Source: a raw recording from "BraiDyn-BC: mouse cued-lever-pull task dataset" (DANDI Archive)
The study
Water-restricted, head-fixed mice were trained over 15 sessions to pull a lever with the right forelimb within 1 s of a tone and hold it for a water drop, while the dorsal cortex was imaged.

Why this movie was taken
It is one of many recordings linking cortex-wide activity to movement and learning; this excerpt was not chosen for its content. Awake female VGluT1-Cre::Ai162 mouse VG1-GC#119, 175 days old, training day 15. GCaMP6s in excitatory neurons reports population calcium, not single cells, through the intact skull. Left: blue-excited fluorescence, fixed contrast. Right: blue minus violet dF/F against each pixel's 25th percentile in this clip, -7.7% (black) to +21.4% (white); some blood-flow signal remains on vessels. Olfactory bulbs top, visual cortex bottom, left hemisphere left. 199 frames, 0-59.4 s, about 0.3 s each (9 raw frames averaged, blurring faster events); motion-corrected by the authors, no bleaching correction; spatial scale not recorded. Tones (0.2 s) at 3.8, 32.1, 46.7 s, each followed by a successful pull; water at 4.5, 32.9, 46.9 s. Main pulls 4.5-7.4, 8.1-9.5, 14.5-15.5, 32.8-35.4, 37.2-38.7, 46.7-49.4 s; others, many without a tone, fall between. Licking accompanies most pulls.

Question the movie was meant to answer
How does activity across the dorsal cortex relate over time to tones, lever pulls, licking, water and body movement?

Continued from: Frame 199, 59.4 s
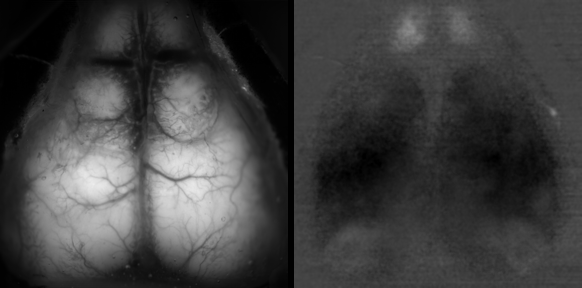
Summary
The dorsal cortex works as linked areas whose excitatory neurons share thalamic, arousal, callosal and sensory drive while local inhibition limits recurrent firing. GCaMP6s reported their summed calcium, lagging the spikes. Over a minute the network repeatedly moved between broad activation and deep bilateral suppression, and these swings followed the animal's movement. In 2 s bins, mean cortical signal rose with the load sensor (r about 0.7), strongly in motor and limb cortex and weakly in visual cortex. The deepest troughs (4.2, 18.0, 27.3, 32.1 s) came during or just after still periods. In the first two rewarded trials, frontal, visual and retrosplenial areas rose before limb somatosensory cortex (4.8–5.4 s; 32.4–34.2 s). In the third, left visual cortex rose before the tone and limb cortex joined within about 0.3 s (46.2–46.8 s). Untoned pulls brought similar rises (14.5, 18.7, 21.8, 27.8, 42.8, 53.1 and 57.1 s). Limb activity often outlasted pulls, then collapsed, as at 18.0 and 51.9 s. Suppression was patterned: visual cortex was low at 40.5 s while an anterolateral motor and mouth band stayed active during licking; somatosensory cortex was lowest at 18.0 and 32.1 s. The olfactory bulbs trailed the cortex by about 0.6 s.

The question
The movie answers this partly. Pulling, licking and body movement were accompanied by strong bilateral sensorimotor activity, with or without a tone, usually within about 0.3 s of pull onset. Visual cortex often weakened while limb activity persisted (6.6–9.0, 34.2–38.1 and 47.7–49.2 s). No separate tone response was clear: activity changed before the first tone (3.3–3.6 s) and the third (46.2–46.5 s), the first was followed by collapse, and the third pull coincided with its tone. Only the second tone was followed by a medial-first recovery (32.4 s), which untoned pulls also showed. Water came too soon after pull onset to separate reward from licking and movement. Three trials, slow GCaMP6s and a midline vessel flare locked to pulls prevent firm conclusions about timing or cause.

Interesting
1. Medial cortex rose before limb cortex and before the lever moved in some untoned pulls: secondary motor at 18.3 s (pull 18.7 s), retrosplenial at 42.0 s (pull 42.8 s) and weakly at 56.7 s (pull 57.1 s), while midline veins were quiet. This probably reflects movement preparation; other mice show cortical activity predicting self-initiated pulls seconds ahead (PMC9671502). Confidence is moderate, because there are few pulls and the veins flared at 27.6 and 57.0 s. Test with many pulls, face and paw video, better haemodynamic correction and medial cortical silencing.

2. The olfactory bulbs often looked uncoupled from cortex, bright as it collapsed (30.0, 51.9 s) and dark as it recovered (28.2, 33.0 s), but a delay explains much of this: bulb signal followed cortical signal by 0.6 s (r about 0.6), with a similar lag of 0.6–1.2 s in three other recordings. Sniffing linked to movement, which is known to shape bulb output (PMC3610170), is a likely cause. I am fairly sure of the lag, less so of the cause, since breathing was not recorded. Test by recording respiration and briefly blocking the nostrils.

3. The two visual cortices sometimes diverged, as at 30.0 s (right stronger) and 45.6 s (right far below left). Unequal visual input or local inhibition could cause this. Confidence in the asymmetry is high, in its cause low. Test with eye tracking, darkness and cell-resolved imaging of inhibitory neurons.

